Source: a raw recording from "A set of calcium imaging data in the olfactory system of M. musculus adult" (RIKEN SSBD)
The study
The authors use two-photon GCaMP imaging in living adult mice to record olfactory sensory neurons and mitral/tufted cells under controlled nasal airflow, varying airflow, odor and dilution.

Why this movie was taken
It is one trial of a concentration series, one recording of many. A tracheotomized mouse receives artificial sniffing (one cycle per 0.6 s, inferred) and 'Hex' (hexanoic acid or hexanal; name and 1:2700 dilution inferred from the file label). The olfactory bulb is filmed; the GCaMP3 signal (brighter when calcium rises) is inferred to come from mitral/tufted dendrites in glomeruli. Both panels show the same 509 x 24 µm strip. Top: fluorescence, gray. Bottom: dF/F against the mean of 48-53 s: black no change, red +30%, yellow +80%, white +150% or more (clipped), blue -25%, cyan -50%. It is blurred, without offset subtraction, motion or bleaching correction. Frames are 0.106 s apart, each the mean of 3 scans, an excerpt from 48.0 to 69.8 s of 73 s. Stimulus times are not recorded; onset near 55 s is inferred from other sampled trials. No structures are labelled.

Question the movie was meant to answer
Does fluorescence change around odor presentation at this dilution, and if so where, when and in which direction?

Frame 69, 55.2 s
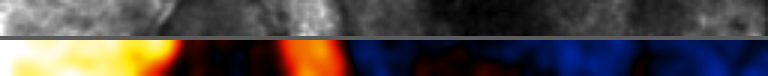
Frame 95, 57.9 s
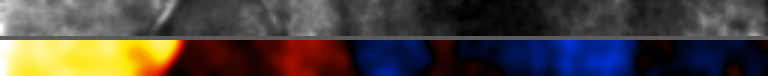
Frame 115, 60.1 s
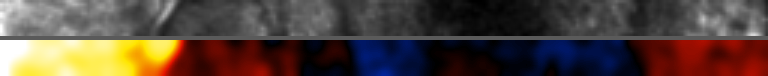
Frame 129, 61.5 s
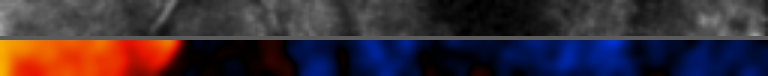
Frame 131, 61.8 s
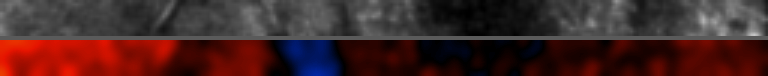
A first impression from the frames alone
One unit goes through four states after a single odor pulse: brief excitation, adaptation, late suppression that outlasts the odor response, then a delayed sniff-locked rebound. Frames: the unit jumps at 55.2 s, peaks near 130% around 55.5 s and steps down sniff by sniff to about 25% at 57.0 s, while the wide region stays strong. It is slipping below its mean by about 61.0-61.5 s, before the wide response has ended. It stays 8-16% low to about 63.5 s with sharp edges and little rhythm, then peaks with each sniff at about 13, 23 and 28% (64.3-65.6 s), falling abruptly to 12-17% afterwards. Established: adaptation, presynaptic inhibition and rebound excitability all occur in bulb circuits. Inference: the trough begins seconds after excitation has mostly decayed, so a simple afterhyperpolarization scaled to prior firing fits poorly. Accumulating lateral inhibition or reduced sensory input, followed by rebound, fits better. The one-sniff drop after the 28% peak is also unexplained.

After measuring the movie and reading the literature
After odor ends, one glomerulus silences, then overshoots
In one mouse, a small input unit of the smell centre fired briefly to an odor, dipped below its normal level for about two seconds when the odor left, and then pulsed more strongly than before with each artificial sniff; this full sequence appeared in two of three recordings, and why it happens was not tested.

What cannot be tested comes first. There are no valve times, no sensory-axon signal and no drug condition, so the cause of the sequence is untested. The likely source paper could not be read.

Each glomerulus gathers sensory neurons of one receptor type, and here its mitral/tufted dendrites pulse with every artificial sniff even before odor. One glomerulus-sized band, 40-45 µm wide, behaves as the reader described. It is excited, adapts over about three seconds, falls below its earlier level with little rhythm for about three sniffs, and then pulses more strongly than before. The trough lies far outside pre-odor variation (lowest 10-frame mean -20% against -5%), and the rebound's sniff amplitude exceeds every pre-odor window (10.6-12.0 against 7.6-9.4). The image does not shift sideways and adjacent tissue brightens, so movement, bleaching or averaging are poor explanations.

The full sequence occurs in 2 of 3 movies of the same field, both with Hex. Butyric acid gives the trough without a rebound by the end of the excerpt. The sharp drop after the largest rebound peak occurs in 1 of 2 and may be sampling.

The main revision is timing. Extending the adaptation curve predicts a level 5-8% above baseline just after odor; the measured levels are 6-19% below, in 3 of 3 movies. The unit therefore falls as the odor response ends instead of sinking slowly. In this movie the fall does begin about one sniff before neighbours recover, which leaves some room for the reader's account.

Is the suppression the unit's own? All 10 of 10 bins held down during odor rose afterwards, so inhibition shared across the field had lifted. All 7 bins that fell at once had been excited, and none of 27 others did. But only 7 of 36 excited bins fell, five of them in this unit, and the much more strongly excited wide region did not. Excitation is thus not sufficient, and no rule for glomeruli in general is supported. Adapted sensory input, terminal self-inhibition, intrinsic hyperpolarization and a pathway aimed at this unit all remain possible; I favour the unit's own pathway at about 50%.

The rebound is close in phase to the pre-odor airflow response, suggesting recovery with overshoot. Yet the wide region rebounds only at the higher concentration, as lingering odor would predict, and the phase of weak odor responses is unknown.

The nearest paper opened, PMC13066794, reports activity after odor inverted relative to activity during it, in mouse glomeruli. The silence and the neighbours' release fit that known kind. What remains is the reversal, after about three sniffs, into a sniff-locked overshoot in one glomerulus, in one mouse, in 2 of 3 recordings.

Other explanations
1. Lateral inhibition or its slow aftermath (reader's preferred), about 25%. For: the wide region is active for 6 s, and in this movie the unit's fall starts about one sniff before that activity ends. Against: the trough is deepest once the wide region is near baseline, while 10 of 10 laterally suppressed bins are released. An inhibitory pathway onto this unit alone is not excluded.

2. Intrinsic slow afterhyperpolarization alone, about 15%. For: all 7 bins that fell at once had been excited. Against: most firing ended 3-4 s earlier, the fall is abrupt (3 of 3), and at 1:300 the unit was rising just before it. It overlaps with the best explanation.

3. Rebound as response to residual odor after recovery from adaptation, about 40% for the rebound. For: the wide region rebounds at 1:300 (sniff amplitude 19.8 against 8.2) but not at 1:2700, and the unit's rebound is somewhat larger at 1:300. Against: phase near that of airflow. But phase at very weak odor was never measured, so this argument is weak.

4. Motion, focus, bleaching, blood flow, <3%. Against: zero x-shift, sharp borders, opposite sign next door, 3 of 3 troughs.

5. Indicator undershoot, <5%. Against: the more strongly excited wide region does not undershoot at once.

6. Silence of spontaneous activity rather than active inhibition: fully compatible with the trough depth; this is a description of the best explanation, not excluded by it.

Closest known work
NEAREST: PMC13066794 (opened in part). Two-photon imaging of mitral/tufted dendrites in mouse glomeruli: population activity after odor is inverted relative to activity during odor; in locust, excited cells fall silent and suppressed ones activate. Same: silence in this excited unit, release in suppressed bins (10 of 10 here). Left as new: in one glomerulus the inversion lasts about three sniffs and then reverses into sniff-locked overshoot (2 of 3 movies); not described in the passages read. Differs also in being population-level and GCaMP6f.

PMC8059884 (opened): adapting and biphasic glutamate responses; suppressed calcium nearly always accompanied by suppressed glutamate. Differs: mainly the odor period.

PMC8474650 (opened): mitral/tufted adaptation partly within the bulb. Differs: no post-odor rebound in passages read.

PMC4585128 (opened): habituation after 30 s odor, attributed to the periphery. Differs: minutes, tested with odor pulses.

PMC6397952 (opened): ON/OFF-like M/T responses to concentration steps. Differs: spiking, no such sequence in passages read.

PMC3578271 (opened): OFF and inhibited juxtaglomerular cells. Differs: cell type.

PMC3610170 (opened): apparent offset responses from sniff changes. Differs: here sniffing is artificial with an apparently constant period.

PMC5719977 (opened, no matching passage): mitral cells adapt to backgrounds, from the abstract only.

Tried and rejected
- 'Excited glomeruli undershoot' as a rule: rejected, 7 of 36 excited bins, 5 of them this unit. The earlier region-level correlation (Spearman -0.53, p=0.025, 18 non-independent pairs) rested on hand-drawn regions and is not used as support.
- 'Far' region as a clean comparison: weakened. After butyric acid it falls below range only later (2 of 3 bins at 2.6-5 s, 0 of 3 at 0.4-2.2 s).
- Right region: stays far above baseline after butyric acid (4 of 4 bins), and drifts below after Hex without having been excited (4 of 4 bins in main, 3 of 4 at 1:300).
- Unit bins at 1:300: one of the two goes below range, the other is lower but within it.
- Extra phase lag of the rebound: depends on the fitted period (a check against), dropped.
- One-sniff drop: 1 of 2 rebound movies.
- Could processing have made it? Frames average 3 scans (0.106 s, 5.7 per sniff), so peak heights jitter and single-sniff differences are unreliable; this cannot create a 1.8 s trough. The dF/F baseline sets the zero line but not the fall, the rebound or the loss of rhythm. It is one optical section, so stacking is not a factor, though out-of-focus light is. The excerpt ends at 69.8 s, so the end of the rebound, and any late rebound after butyric acid, are unseen.
- Lateral shift, repeated frames, saturation: none that matter. Axial shift could not be measured directly.

